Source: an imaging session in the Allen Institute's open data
# A motor cortex neuron that waits for the spout

A brain–computer interface is meant to run in one direction: a neuron fires and a device moves. In this session, much of the traffic ran the other way. One neuron in a mouse's motor cortex had been put in charge of a water spout, yet it seldom burst while the spout was far away. The spout crept toward the mouse anyway, pushed largely by noise in the measurement of that neuron. Other cortical cells responded to each small advance, and some grew more active as the spout came closer. Once the spout was more than halfway in, the controlling neuron became about twelve times more likely to burst, and a burst nearly always finished the trip.

The noise supplied a natural experiment. It moved the spout at irregular moments, so the circuit's response to the device can be partly separated from its command of the device.

## The circuit and the task

Layer 2/3 of motor cortex is a recurrent network of excitatory neurons and local inhibitory cells. It receives sensory and thalamic input and feeds the deeper layers that send commands out of the cortex. It is therefore a natural place for news about the world to be turned into action.

The mouse was a one-year-old male whose excitatory neurons made the calcium indicator GCaMP6s. Twenty-two hand-picked cells were followed 125 µm below the surface of primary motor cortex, at 19 images per second. Activity is given here as the percentage rise in fluorescence above a cell's baseline.

Each trial opened with a sound and with the spout withdrawn. Whenever the fluorescence of one cell, the conditioned neuron, exceeded a fixed threshold, it drove the spout forward in steps of about 0.7 mm, faster for a brighter signal. Nine steps within ten seconds made water available, and a lick released it. The mouse earned 26 rewards in 70 trials over 17 minutes and collected each within a quarter of a second.

In a study of this task by Daie and colleagues (2026, bioRxiv preprint), mice typically raised the conditioned neuron's activity within tens of trials while most other cells changed little. Brief bursts produced most of the spout's travel, and a pole on the spout let the whiskers sense its approach. Here the spout travelled differently.

Two features limit what can be seen. After each trial the rig entered a blue-light stimulation period, during which the image went dark for about 2.3 seconds. The records do not say what was illuminated, or whether any cell was light-sensitive. And the only behaviour available is the tongue's contact with the spout, so whisking, limb movements and licks that fell short are invisible.

## Most of the spout's travel came without a burst

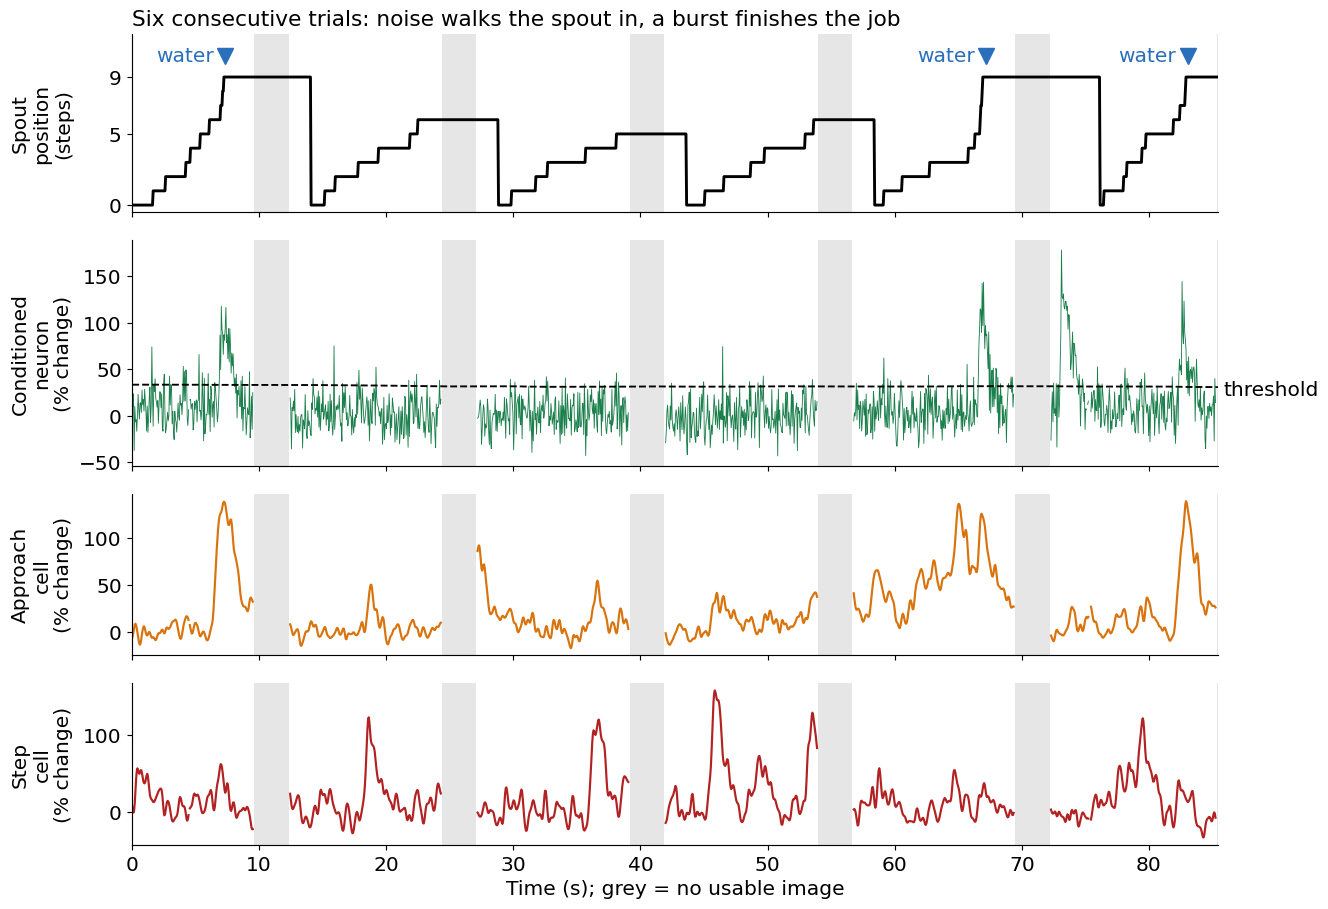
The conditioned neuron burst only 22 times during the task, counting as a burst any sustained rise of at least 50%. A typical burst doubled its fluorescence. Between bursts its signal jittered from image to image, and the threshold lay only about 1.6 standard deviations of that jitter above the mean. The signal therefore exceeded threshold in 7% of images taken between bursts.

Those crossings were enough to move the spout. Of 447 steps made during trials, 353, or 79%, fell outside bursts. Even on failed trials the spout typically advanced five steps. Bursts did most or all of the work for only five of the 26 rewards, and supplied the last two to five steps for 13 others. The remaining eight came without a burst, but six of them included a smaller rise of about 40%. Jitter alone thus seldom earned water: the neuron rose by at least 35% on 24 of 26 rewarded trials and on only 3 of 44 failures.

The probable source of most small crossings is photon noise. Of the excursions above threshold, 89% lasted a single image, far too brief for a calcium transient from this slow indicator. Random jitter on a steady baseline reproduced about four-fifths of the time spent above threshold. Small real transients and glow from surrounding tissue probably supplied the rest, so the steps were largely, but not perfectly, independent of the brain.

## The conditioned neuron burst when the spout was close

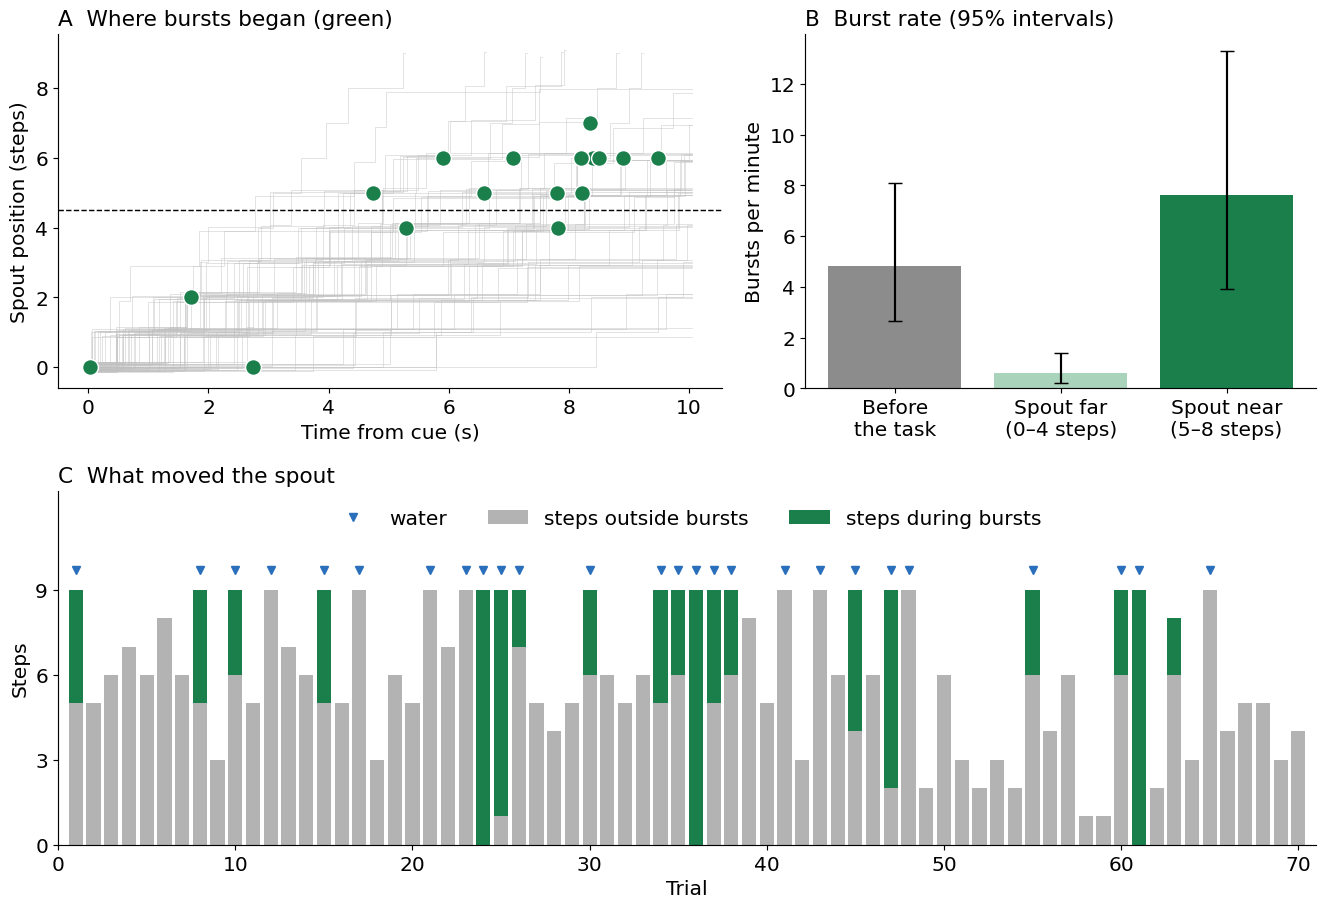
Seventeen bursts began during trials. Twelve began with the spout already five or more steps in, although the spout spent only 95 seconds there, against 495 seconds farther out. That is 7.6 bursts per minute with the spout near and 0.6 with it far (panels A and B). Counting rises as small as 30% narrows the contrast to about sevenfold. Sixteen of the 17 bursts led to water.

The spout is usually near late in a trial, so a neuron that simply counted seconds could give the same impression. The irregular steps separate these readings. In the second half of trials, the neuron burst 11 times in 85 seconds with the spout near, and twice in 183 seconds with it far. Timing alone predicted about five near-spout bursts in the session instead of twelve (p < 0.001). The excess remained when position was taken a full second before each burst, so the bursts did not create it by moving the spout themselves.

The comparison with rest is unexpected. In two short recordings before the task, one of them also broken by dark periods, this neuron burst 4.8 and 5.4 times per minute. The near-spout rate is not clearly above that, whereas the far-spout rate is about an eighth of it. The neuron was quietest in just the situation where a burst would have helped most. Part of the drop could reflect selection, since a cell may be picked for having been lively that day, but selection cannot explain the contrast between near and far.

One plausible mechanism is that waiting for the spout holds this cell down, and that input related to the approaching spout, or to preparing a lick, releases it. Bursts preceded the first tongue contact by a median of 0.65 seconds, partly because they brought the spout within reach. Five further bursts appeared between trials, including the largest of the session, a rise of over 600%. Two of these ran into the next trial and brought the spout in within 0.7 seconds.

## A single step excited some cells and suppressed others

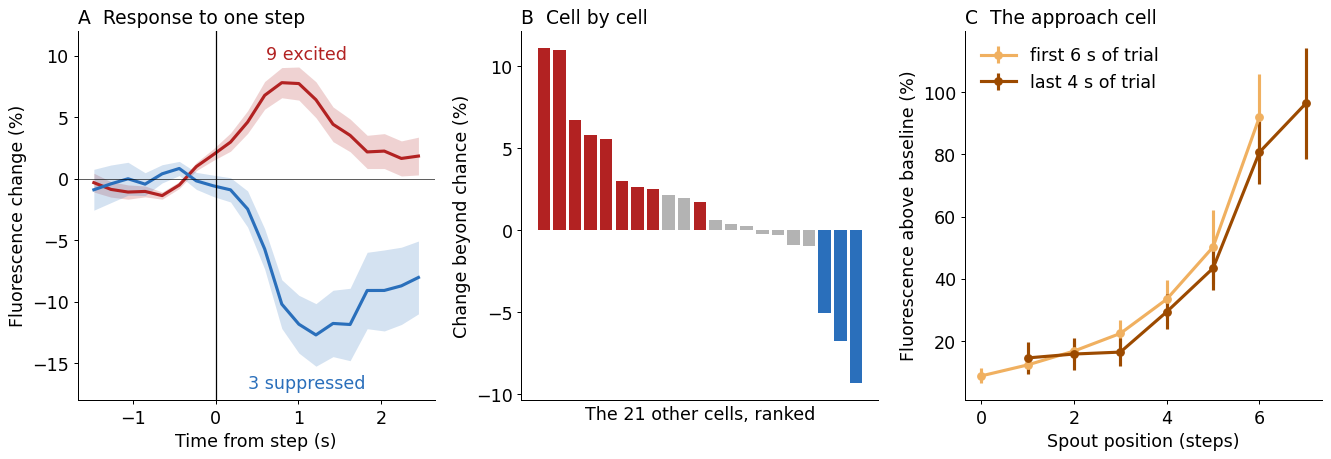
About half of the other 21 cells responded to steps made outside bursts and before any licking. Nine were excited, four of them only marginally, and three were suppressed, compared with the same moments in other trials (panels A and B). Averaged over about a second, the two strongest excitations were about 11% per step, and the suppressions were 5–9%. Excitation peaked about 0.8 seconds after the step, and suppression was deepest at about 1.2 seconds. The pattern across cells repeated closely between odd and even trials (correlation 0.91).

One strongly excited neuron, here called the step cell, responded about equally to early and late steps: 14% for the first two, and 13% for the fifth onward. It was also the only one of the 22 cells with a reliable response at the start of a trial, a rise of 20%. The spout withdraws at almost the same instant as the sound plays, so even that response may have been to spout movement.

Cause could run backward here, because a rise in local activity might brighten the conditioned neuron's surroundings and so produce a step. Indeed, the excited group began to climb slightly about 0.4 seconds before steps. However, the smallest threshold crossings often failed to move the spout. Among crossings not closely preceded by a step, the excited cells rose by 8% after 234 that moved it and fell by 2% after 117 that did not. The suppressed cells showed the opposite contrast. Most of the response thus depended on the spout actually moving. A general brightening of the tissue would also not push different cells in opposite directions, although it may account for the weakest excitations.

The likely route is sensory: the mouse feels or hears the step, and that signal, or the small movement it provokes, reaches motor cortex. The suppression could reflect local inhibition or lost excitation, and its lateness is expected from the indicator's slow decay. Feedback of this kind can matter for control. Abbasi and colleagues (2023, Science Advances) found that mice learned a motor-cortex interface when given orderly feedback through stimulation of whisker sensory cortex, and did not learn it without feedback.

## One cell tracked the approach, but only a gradual one

The most striking neuron, the approach cell, responded more strongly the closer the spout came. Its fluorescence rose on average by 6% after each of the first two steps, by 15% after the third and fourth, and by 34% after later ones. Its mean level climbed from under 10% above baseline at the starting position to 42% at five steps and about 100% at seven. The curve was nearly the same early and late in a trial (panel C above). It is an average of abrupt surges, each roughly doubling the cell's fluorescence for a second or two, which nearness made more frequent. On held-out trials, spout position predicted 22% of the cell's variance, and elapsed time only 5%. Eight other cells carried some information about position beyond time, but all were much weaker.

Neither water nor tongue contact was needed. On failed trials without a single lick, the approach cell still reached 57% at six steps. Brain motion is a more serious rival, because small shifts of the image accounted for up to 30% of this cell's variance, more than for any other cell. Yet when the brain was displaced sideways by less than half a micrometre, the cell still rose from about 15% with the spout far to 47% with it near.

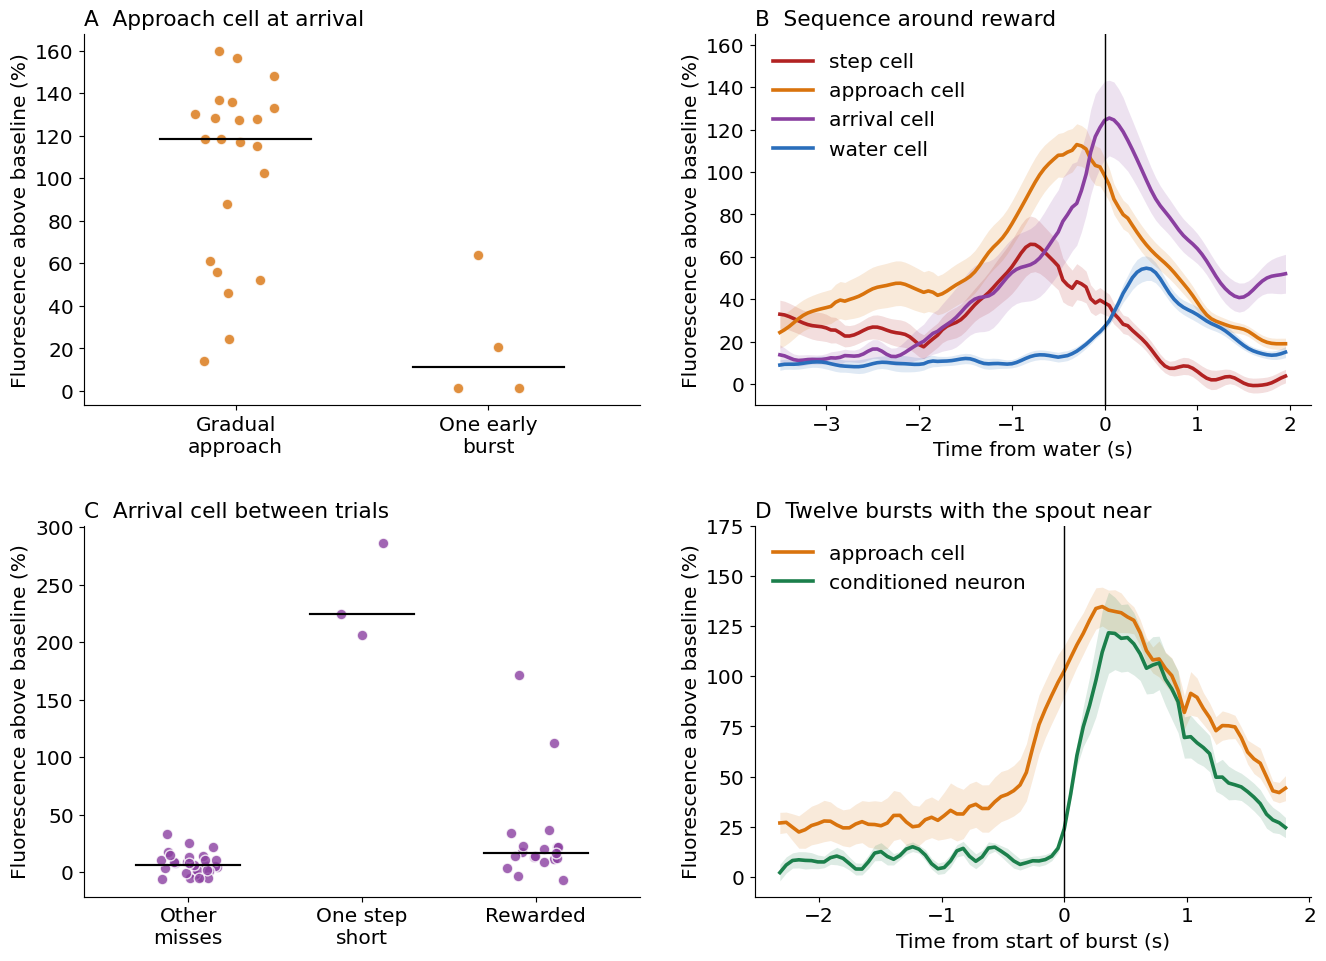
The cell was nevertheless not a gauge of distance. Between trials, with the spout parked at the mouth after a reward, it sat at baseline. And on four trials in which one early burst swept the spout in, its median activity at arrival was only 11%, against 119% on the 22 gradual approaches (panel A).

A reasonable guess is that the approach cell reflects anticipation, or a shift of posture that the mouse makes when the spout is almost within reach. A sudden arrival would leave no time for either. Four trials make this a suggestion only.

## Arrival handed activity to a different set of cells

On gradual approaches, four example cells peaked in order (panel B). The step cell peaked about 0.8 seconds before water and the approach cell about 0.3 seconds before. An arrival cell peaked at delivery, and a water cell about 0.5 seconds after. Four cells rose clearly around delivery, by 16–49%. The most dependable was the water cell, which rose on 24 of 25 measurable rewards. On three trials with early licks, it peaked just after the water on two and at the first lick on the third, so either may drive it.

Continued drinking was a comparatively quiet state. Around two seconds after water, while the mouse was generally still licking, 13 of the 21 other cells were less active than in the second before it. These cells were more engaged by getting to the water than by consuming it.

The arrival cell behaved remarkably when the spout almost arrived. Three trials ended with the spout one step short, and the mouse licked at it without reward. In the pause after each, this cell stood 210–290% above baseline (panel C). These were its three highest values in 53 measurable pauses. Its median was 16% after rewards and 6% after other failures. It also reached about 300% on the three rewarded trials with early licks, again at a spout one step short. It may be driven by effortful reaching with the tongue, or by an expectation that went unmet; these few events cannot decide.

Another cell looked at first like a memory of success. Some five to six seconds after water it averaged 35% above baseline, against 10% in the same pause after failures, and the difference held in pauses without licks. But it too was strongly active after the three near misses. A spout lingering by the mouth explains it more simply than a stored outcome does.

## Part of the step-driven group existed before the task

The population did not move as one. The median correlation between pairs of cells during the task was only 0.06. Within that loose background, however, the approach cell had partners. In three minutes of recording before the task, it and two other cells, both only marginally excited by steps, rose together in two episodes lasting several seconds each, giving correlations of 0.76 and 0.84. During the task these fell to about 0.4, so the three are unlikely to be parts of one cell.

More generally, cells that fluctuated with the approach cell before the task tended to be those that steps later excited (rank correlation 0.62 across 20 cells, and 0.60 in the other short recording). The whole pattern of pairwise correlations was modestly preserved from rest to task (correlation 0.35). The spout therefore seems to have recruited an existing group, bound by shared input or mutual connections, which perhaps accompanies some movement that the mouse also makes spontaneously. This inference leans on a handful of episodes.

At rest the conditioned neuron was an outsider to this group. Its correlation with the approach cell was −0.06 before the task and 0.21 during it. Yet with the spout near, the approach cell surged just ahead of eight of twelve bursts and together with the rest, a median lead of 0.3 seconds (panel D above). It climbed from 28% a second before a burst to 87% in the last quarter-second, against 58% at those spout positions generally. Only about a third of its near-spout surges were followed by a burst. A shared input could explain this order as well as a connection between the cells could.

## The help from noise faded as the signal dimmed

The mouse succeeded on 6 of the first 20 trials, 16 of the next 28, and 4 of the last 22. It is tempting to read this as learning followed by fatigue, and the early gain is close to the average of 23 percentage points that Daie and colleagues found by trial 40. However, a rise and fall this large appears by chance in about a quarter of random reorderings of the same outcomes, so learning is neither shown nor excluded. The conditioned neuron's habit was present from the first imaged trial, though earlier training is unknown. Its first four bursts all started with the spout five or six steps in.

What clearly changed was the assistance from noise. In the last 22 trials, the neuron's fluorescence between bursts was about 4% lower than before. Because the threshold sat in the tail of the noise, that small dimming went with a halving of time above threshold, from 8.3% to 4.3%. Steps outside bursts slowed from 0.70 to 0.41 per second, and they carried the spout to the five-step mark on 36% of trials, down from 81%. Restoring the lost brightness would recover a little over half of the missing crossings. Bleaching, a slight shift in focus, or less background activity could each cause such dimming.

The circuit itself remained responsive. The step cell and the approach cell answered steps at least as strongly in the second half of the session as in the first. In the last 22 trials the conditioned neuron still burst three times in the mere 14 seconds that the spout spent near. The likeliest reading is that it kept its habit and lost its opportunities.

## What this session suggests

In this one mouse, the spout and the cortex formed a loop that could amplify a head start. Noise advanced the spout, the advance recruited a subset of layer 2/3 cells, and with the spout near, the conditioned neuron was far more likely to deliver the remaining steps. The dependence on spout position and the responses to single steps are measured. Whether touch, sound, arousal or unseen movements carry those effects is unknown.

It is a guess that such an arrangement slows learning, because most steps came without a burst. If the loop works as described, raising the threshold above the noise should at first leave this neuron with few bursts during trials, and stepping the spout halfway in by hand should bring them back.

